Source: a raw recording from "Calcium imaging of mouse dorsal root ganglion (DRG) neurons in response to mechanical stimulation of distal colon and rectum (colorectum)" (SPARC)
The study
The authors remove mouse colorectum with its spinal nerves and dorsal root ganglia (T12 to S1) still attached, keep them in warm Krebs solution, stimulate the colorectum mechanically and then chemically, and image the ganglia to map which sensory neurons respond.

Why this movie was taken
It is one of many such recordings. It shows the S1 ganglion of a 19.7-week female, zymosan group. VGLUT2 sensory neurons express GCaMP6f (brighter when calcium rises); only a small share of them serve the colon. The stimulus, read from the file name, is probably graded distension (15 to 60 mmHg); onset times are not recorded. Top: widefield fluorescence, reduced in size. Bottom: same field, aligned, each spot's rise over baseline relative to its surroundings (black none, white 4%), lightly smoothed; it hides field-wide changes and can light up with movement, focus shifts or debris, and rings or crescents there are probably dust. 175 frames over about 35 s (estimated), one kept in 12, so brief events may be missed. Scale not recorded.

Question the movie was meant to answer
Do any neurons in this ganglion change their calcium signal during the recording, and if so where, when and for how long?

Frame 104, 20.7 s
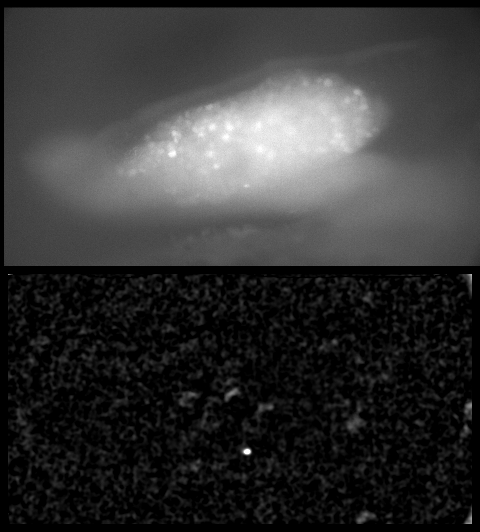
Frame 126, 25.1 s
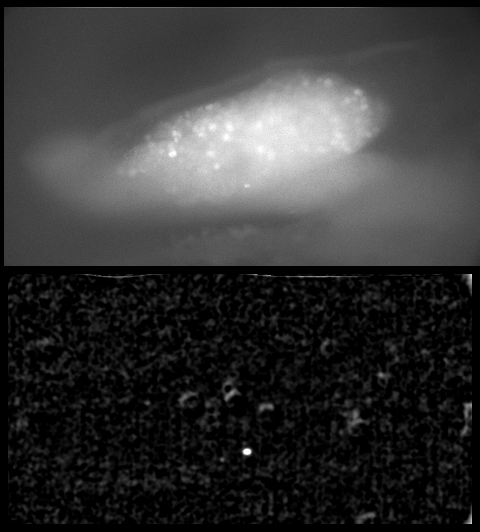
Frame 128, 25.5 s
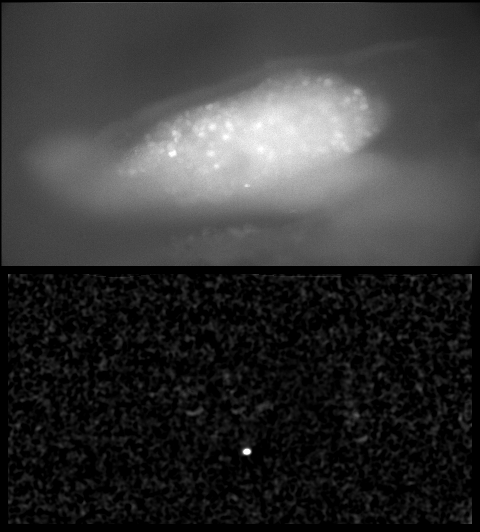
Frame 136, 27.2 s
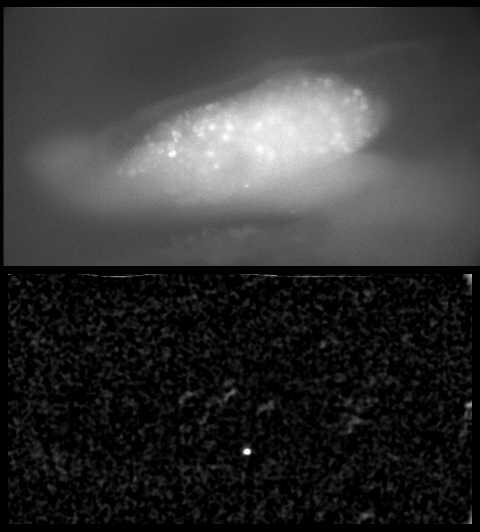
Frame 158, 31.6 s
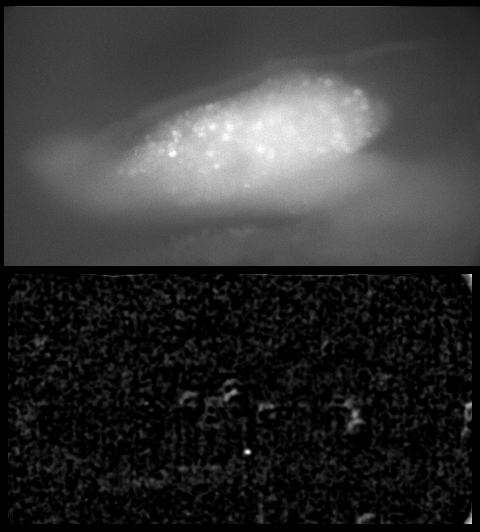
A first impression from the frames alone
The strongest late rise starts after one release, and its two phases of decline begin at the next two releases. Seen: the signal begins at about 19.7 s, roughly 0.7 s after the second pull ends and before the third. It climbs to about 23.5 s and holds. Decline starts within a few tenths of a second of release at 25.5 s, nearly levels off during the fourth pull, and the final fall starts at about 32.4 s, just after the fourth release. The earlier notes treated the first decline as possibly coincidental; two declines and a plateau aligned with the pulls make modulation by gut load more worth testing. Inference: a neuron triggered by release or by its own rhythm and then sustained by distension, with each release withdrawing drive. Field-level or focus changes at release could distort the trace.

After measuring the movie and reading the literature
Neuron brightens between gut distensions; load control unproven
One small spot in a mouse sacral sensory ganglion truly brightens for several seconds starting between two stretches of the gut, but with one event and two usable releases the recording cannot tell whether the stretching controls how it fades.

The tests that would settle whether gut load controls this neuron (full frame rate, recorded pressure, irregular steps, a repeat in the same focal plane) cannot be run here. The alignment test that could be run came out against a firm claim: equal or stronger kinks at 5 of 25 shifted positions, p=0.12 with independent placement. The evidence is one event, with two releases and one reload during its decline.

What is seen: a small source at the lower edge of the S1 ganglion brightens by about 25% in the raw panel, while the median of 91 static spots moves by no more than 0.24% at any step. The tissue is displaced four times for about 5 s, matching the published step length; pressures are inferred. The source ignores the first two displacements and leaves baseline at 19.9 s, perhaps 19.5 s, after release 2 and before pull 3. It climbs on through the onset of pull 3 and holds until about 25.3 s.

What favours load control: slope changes at release 3, reload and release 4 are -4.2 +/- 0.6, +1.3 +/- 0.7 and -3.4 +/- 1.0 %/s, all in the predicted direction. What speaks against: after reload the signal falls for nearly 3 s at an unchanged relative rate, the flattening near 30 s matches no step, and without one bright frame the break at release 4 improves the fit only slightly. Kinked traces are ordinary here: 6 of 6 comparators prefer two or three breaks, including 2 of 2 in a shear movie without distension steps. Fully bounded events of similar length are fewer, 2 others in five movies.

One correction: brightness at this place at 0-4 s comes from a smaller source 2 pixels to the left, probably a neighbour. That neighbour rises faintly in 2 of 2 testable gaps, above all 252 placebo positions, but in 0 of 3 gaps of the other distension run, where focus probably differs. It is the best remaining lead to an unloading response; the second of these rises may include light from the larger source.

The late event was absent in 3 of 3 other movies of this ganglion, only one of them a distension run. Nothing in the source paper's searched text discusses ongoing or off-responses. Spontaneous transients in sensory ganglia are known (PMC11017743). I think ongoing activity overlapping the steps is most likely (about 50%), partial load control possible (about 22%), and a step-3 response on an earlier start also possible (about 18%). Cause and mechanism are untested.

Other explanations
(1) Started by release or own rhythm, then partly sustained by load (the reader's idea): about 22%. For: slope changes -4.2 +/- 0.6, +1.3 +/- 0.7 and -3.4 +/- 1.0 at release 3, reload and release 4. Against: alignment p 0.12-0.2; reload does not stop the fall for about 3 s; no start of this source after release 1; the last kink depends heavily on a few frames. Slowing on reload is also what an exponential-like decay would give.
(2) Distension response to step 3 on top of a chance earlier start: about 18%. For: steep climb continues at pull 3, first fall at its end. Against: rise precedes the pull; no new rise at step 4 (adaptation untested).
(3) Two merged neighbouring cells causing the two-phase decay: about 6%. Two sources are likely (about 75%), but the left one stays near zero after 20 s and the halves fall broadly together.
(4) Motion, focus or alignment artefact as the whole event: about 4%. Against: flat controls, silence at earlier steps. It could still shape 1-2% features such as the last kink.

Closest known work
Nearest: PMC11017743 (opened, passages): spontaneous calcium transients in DRG neurons under inflammation, identified by lidocaine block; same kind of event, but L4, in vivo, GCaMP6s, skin. PMC7991386 (opened): same preparation, reporter and steps; classes by step, not by gap onset or release-linked decay. PMC6513768 (opened, in part): same group, L5-S1, same 5-s steps; passages read do not describe events between steps. PMC3791392 (opened, passages): maintained stretch causes ongoing calcium transients in mouse colonic afferent endings; relevant to load-sustained firing, but at endings. What is left as new: only a single start between steps and possible release-linked slope changes, unreplicated.

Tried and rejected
Plateau plus exponential decay to baseline: BIC 56.8, with free floor 44.0, against 32.5 for three breaks and 28.8 for four; break number is therefore not secure. Two-source unmixing as cause of the two-phase decay: rejected. Same source at 0 s and 20 s: rejected by the 2-pixel offset. In the unmixed trace the kink at release 3 is weak (-3.3, quiet SD 2.5) and at release 4 stronger (-10.6), the reverse of the mixed trace's ranking. My first statement that the fall was unaffected by reload was too strong: absolute slope eases by 1-2 SE-scale amounts.
Could processing have produced it? The saturated bottom panel exaggerates the flat hold, so all timings use the raw top panel. Size reduction, 8-bit depth and widefield merging of depth could merge neighbouring cells. Keeping one frame in 12 limits timing to 0.2 s and could hide brief bursts. Integer-like alignment steps coincide with pulls, but control spots stay flat.

